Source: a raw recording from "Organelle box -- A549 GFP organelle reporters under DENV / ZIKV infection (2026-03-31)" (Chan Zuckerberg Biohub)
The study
Live human lung adenocarcinoma cells (A549), each well carrying one GFP-tagged organelle marker, were imaged in 3D on a spinning-disk confocal every 6 h, either uninfected (two wells) or infected with Dengue or Zika virus. The collection allows organelles and cell shape to be compared across these conditions.

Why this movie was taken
It is one of nine fields from the Zika well (D2) with this marker; nobody chose it for what it shows. Left panel: GFP-tagged TOMM20, marking the mitochondrial outer membrane, as a maximum projection that may not span the full cell depth (gamma 0.7; the brightest parts can saturate). Right panel: label-free phase of the same field, one plane. Scale 0.352 µm per pixel. Four frames, at 0, 6, 12 and 18 h after the first; filming began a few hours after virus was added, exact delay and dose not given. No channel reports which cells are infected. Cells may move, divide or detach unseen between frames. Bleaching, drift and focus are uncorrected. Dengue and uninfected movies share the layout and contrast; fields of one well may overlap and are not independent replicates.

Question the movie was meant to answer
Do the TOMM20 pattern, cell shape or cell number change over 18 h in the Zika well, and does any change differ from the uninfected and Dengue wells?

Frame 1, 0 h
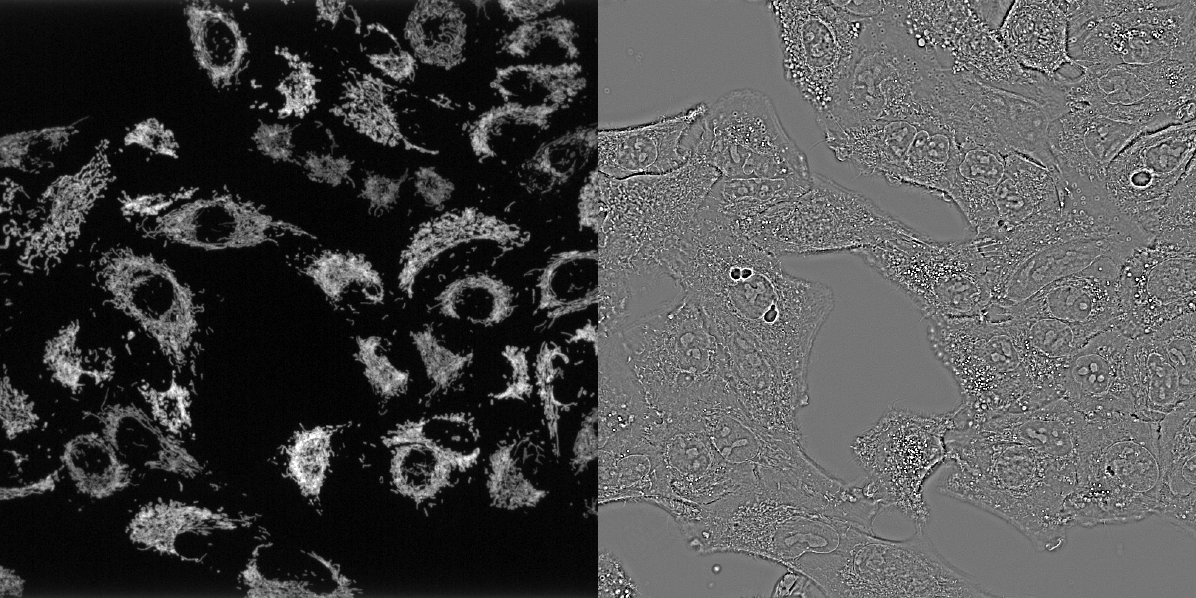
These A549 cells, an epithelial line from a lung adenocarcinoma, carry GFP on TOMM20, a receptor of the outer-membrane complex that imports proteins into mitochondria. The marker therefore shows where mitochondria lie and how they are shaped, but not how well they respire. Fusion and fission normally keep the network in balance while microtubule motors spread it from around the nucleus. Zika virus replicates on ER membranes that contact mitochondria and surround the nucleus. In other studies, flaviviruses have been reported to elongate or fragment mitochondria depending on virus and cell type, and Zika can vacuolate and kill cells; the experiment asks whether such changes develop here.

At this point, a few hours after virus was added, the cells look largely healthy. They lie flat in a patchy sheet with open gaps, and their nuclei show clear nucleoli. Most mitochondria are threads and short tubules, packed into rings around the nucleus or caps on one side, with a few short pieces toward the periphery. Network density and TOMM20 brightness vary between neighbours, which probably reflects expression and cell thickness. Some cells are rich in granules, perhaps lipid droplets or vesicles, and a few small, refractile round bodies may be debris or vacuoles. None of this identifies an infected cell, so this frame serves as an early reference, not an uninfected baseline.

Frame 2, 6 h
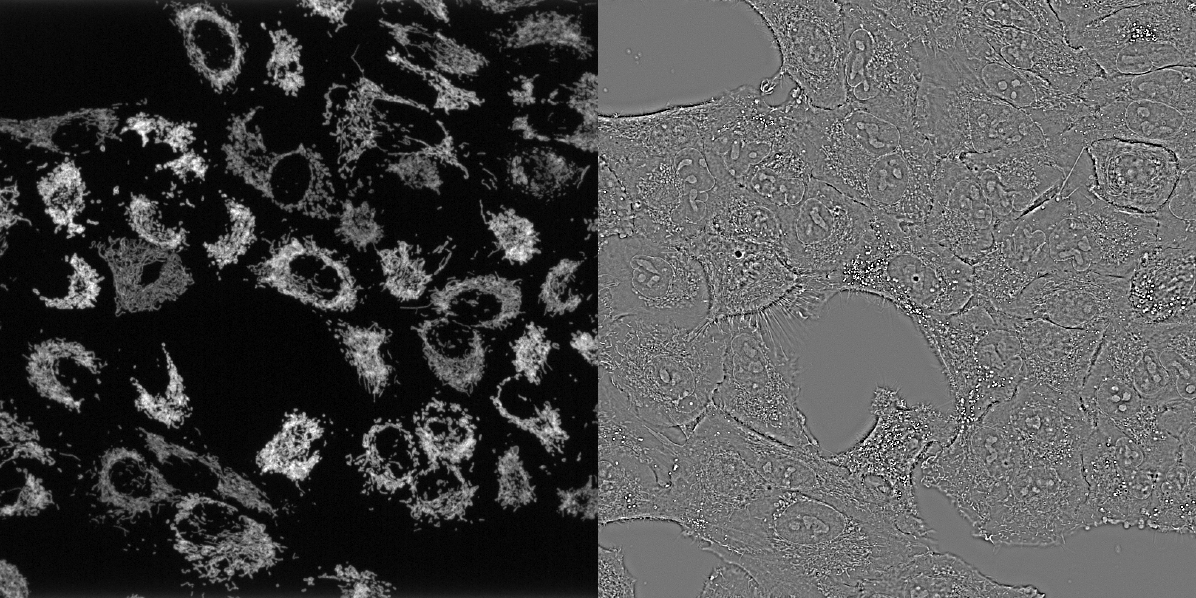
The cells are still motile and adherent, and they are closing the sheet: the narrow gap between the upper cells and those on the left has filled, and the central hole has lost about a third of its area. Spreading and crawling, driven by actin, probably account for most of this, though unseen divisions could add cells. One margin did the opposite: at the hole's upper left, a cell with a taut, concave edge trails a fan of fine straight fibres over ground that cells covered at 0 h, so these are probably retraction fibres. Nuclei and nucleoli remain distinct, with no widespread rounding or vacuolation.

Mitochondria are still mostly perinuclear, but their shape now varies more between cells. In a lower-right group, many have become short rods and dots with clear spaces between them, while close neighbours keep fine threads; short rods and dots are also scattered between some upper-left cells. This suggests a local shift toward fission, or less fusion. The lower-right group had two nuclei at 0 h and now has three, so a division or an arrival is possible, and mitochondria can fragment before mitosis (PMC3542011). Infection is another candidate, since Zika fragments mitochondria in neural cells (PMC7785723), as are stress and imaging light; cell identities are uncertain after 6 h. The granule-rich cell beside the hole keeps a dense network, so granularity alone does not indicate mitochondrial breakdown.

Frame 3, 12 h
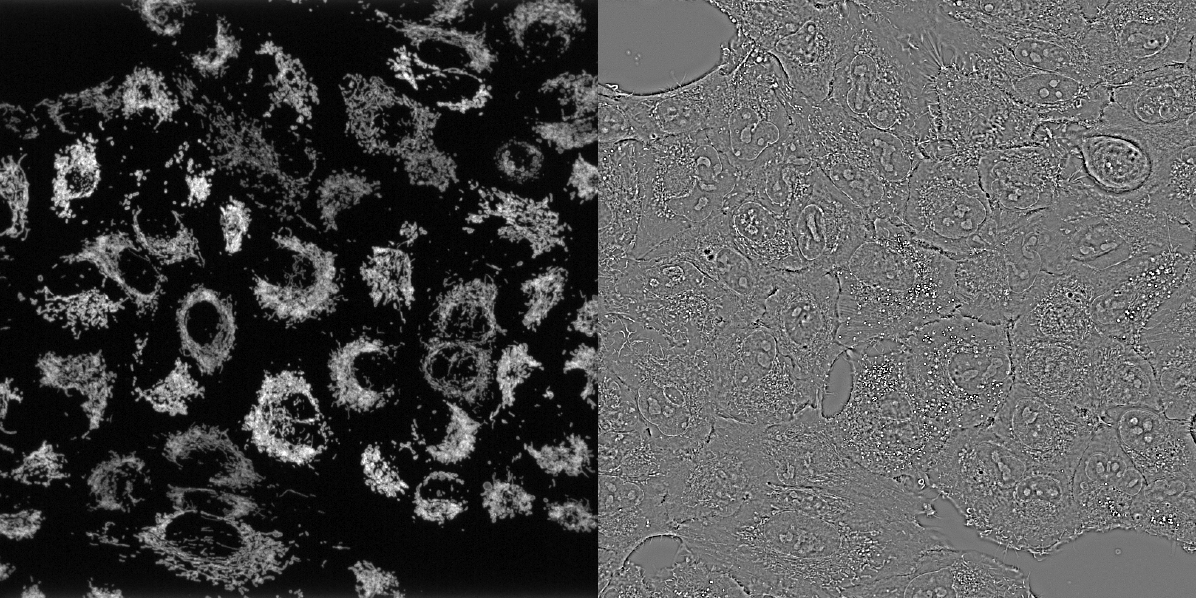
The cells have almost completed the sheet: the central hole is now a narrow slit, and the lower and upper-left gaps have shrunk too. Continued crawling and spreading show that most cells keep working actin and adhesion, so the population as a whole is not yet collapsing.

Some mitochondria now look swollen as well as short. In lower-right cells they are thick rods and beads with hollow centres outlined by TOMM20, and one cell carries a TOMM20-bounded sphere about 3 µm across. Water entering the matrix could inflate them, although small mitochondria curled into rings would look similar. Some upper-left cells also hold short, separate rods and beads, some far from the main cluster, while close neighbours keep fine threads in rings or crescents around the nucleus. The change is therefore patchy, not general; uneven infection, stress or cell-cycle stage could explain this.

Refractile granules, possibly lipid droplets or vesicles, still fill a few cells around the former hole, with no clear rise there since 0 h. At upper right, one cell, probably the sharply outlined one seen at 6 h, has contracted from about 32 by 26 µm to a smooth oval of about 25 by 20 µm. Its mitochondria, weakly labelled in the earlier frames too, now form a smaller ring. It could be rounding before division or beginning to detach or die; no sheet-wide vacuolation accompanies it.

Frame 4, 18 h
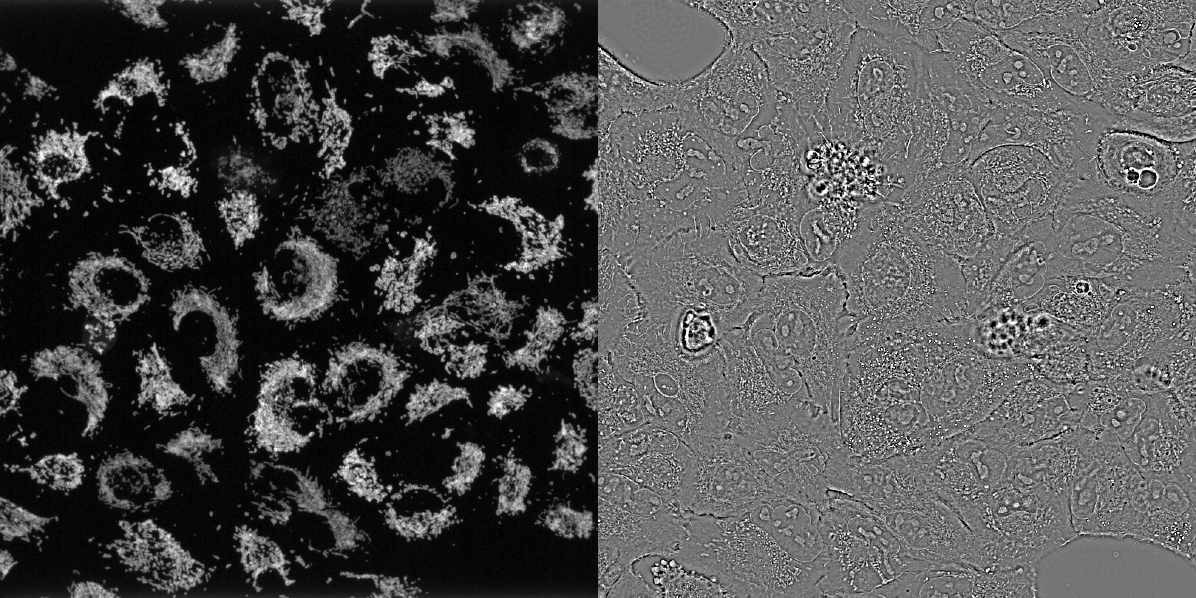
A few cells are now probably dying or breaking down, while the sheet around them keeps closing. Tight clusters of blebs or vacuoles have appeared at upper centre and right of centre, with a shrunken, refractile body at left. The two clusters carry only faint, blurred TOMM20 signal, so organised mitochondria are lost there or lie outside the projected depth. The left body instead holds bright TOMM20 clumps in a diffuse haze, as in a condensed dying cell or a fragment of one. Apoptotic fragmentation or Zika-type vacuolar death would fit, but ordinary turnover or settled debris could look similar; in one study, wild-type A549 cells largely survived Zika for days (PMC7349056).

No daughter pair is seen at the oval cell's position at upper right, and the cell has contracted no further, although its mitochondrial ring is slightly smaller, about 16 by 14 µm. Two large, round, refractile vacuole-like bodies now lie beside the ring. Degeneration is possible, but a similar body lay beside the nucleus of a cell in this position at 0 h, and others in a cell at left, so the vacuoles alone do not show that this cell is dying.

Surviving neighbours have sealed the central slit and shrunk the lower-right gap, so loss is scattered. The short, thick, hollow-centred mitochondria seen at 12 h now appear in more cells, including one right of centre, suggesting that swelling and fragmentation have spread; others keep long threads. Infection is plausible, but nothing in this field marks which cells carry virus.

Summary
A549 cells continually remodel their mitochondria by fusion, fission and transport along microtubules, while actin and adhesion let them spread into a sheet. TOMM20 reports mitochondrial layout here, not respiration. At 0 h the cells formed a patchy sheet, with mostly thread-like or short tubular mitochondria in rings or caps around the nucleus. By 6 h they had narrowed the gaps, although one margin had pulled back and left retraction fibres; a lower-right group and some upper-left cells held more rods and dots. By 12 h the central hole was a slit, and some lower-right mitochondria were thick with hollow centres, suggesting swelling, while neighbours kept threads. One upper-right cell had contracted into an oval. By 18 h the slit had closed, bleb- or vacuole-like clusters had appeared, swollen beads were seen in more cells, and the oval cell held large vacuole-like bodies. The population therefore went on spreading while a few cells probably degenerated. Zika infection is one plausible cause, alongside imaging stress and ordinary turnover.

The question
Partly. Within this field the TOMM20 pattern does change: fragmentation appears in some cells at 6 h and possible swelling at 12 h, but threads persist throughout. Most cells stay flat, and bare ground falls from about 19% to 4% of the field; marked shape change is confined to the oval cell and the degenerating bodies. Nuclei counted by eye rise from roughly 40 to 55, an approximate figure that cannot separate division from immigration; there is no net loss.

Comparison with another Zika field, one Dengue field and three uninfected fields gives limited answers. Gaps close in all of them, so sheet closure is not specific to Zika. Stray mitochondria become less elongated in both Zika fields (median length-to-width ratio 2.2 to 1.9 and 2.4 to 1.8) and in the Dengue field (2.6 to 1.9), but barely change in the uninfected fields (2.2 to 2.0, 2.1 to 2.0 and 1.9 to 2.1). Large bleb clusters appear in the Zika and Dengue fields, by 6 h in Dengue; the uninfected fields show only smaller rough, rounded bodies and some beaded cells. These differences fit an effect shared by both viruses, not one unique to Zika. They are small, with one Zika and one Dengue well, fields from a well are not independent, and infected cells are not marked.

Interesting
1. The upper-right oval cell kept a compact mitochondrial ring from 12 to 18 h while large vacuole-like bodies appeared beside it, as one had in a cell at that position at 0 h. It might be slowly degenerating, filling and emptying large endosomes, or engulfed by a neighbour (entosis), given its smooth outline. Confidence is low; 3D membrane imaging every few minutes, with a ROCK inhibitor and a fluid-phase dye, would separate these.

2. Many cells hold mitochondria in a crescent on one side of the nucleus, strikingly so at 18 h. Viral ER compartments might displace them, but crescents already exist here at 0 h and occur in uninfected wells, so normal polarity is at least as likely. Staining for viral envelope protein or double-stranded RNA, with an ER marker, would test it.

3. Hollow, swollen mitochondria sit in single cells beside thread-bearing neighbours from 12 h. Swelling has been reported in some Zika-infected neural cells (PMC7785723), so these could be the infected cells, but stress could do the same. The pattern is clear, its cause is not; staining the same cells for viral protein, with a membrane-potential dye, would test whether swelling tracks infection.

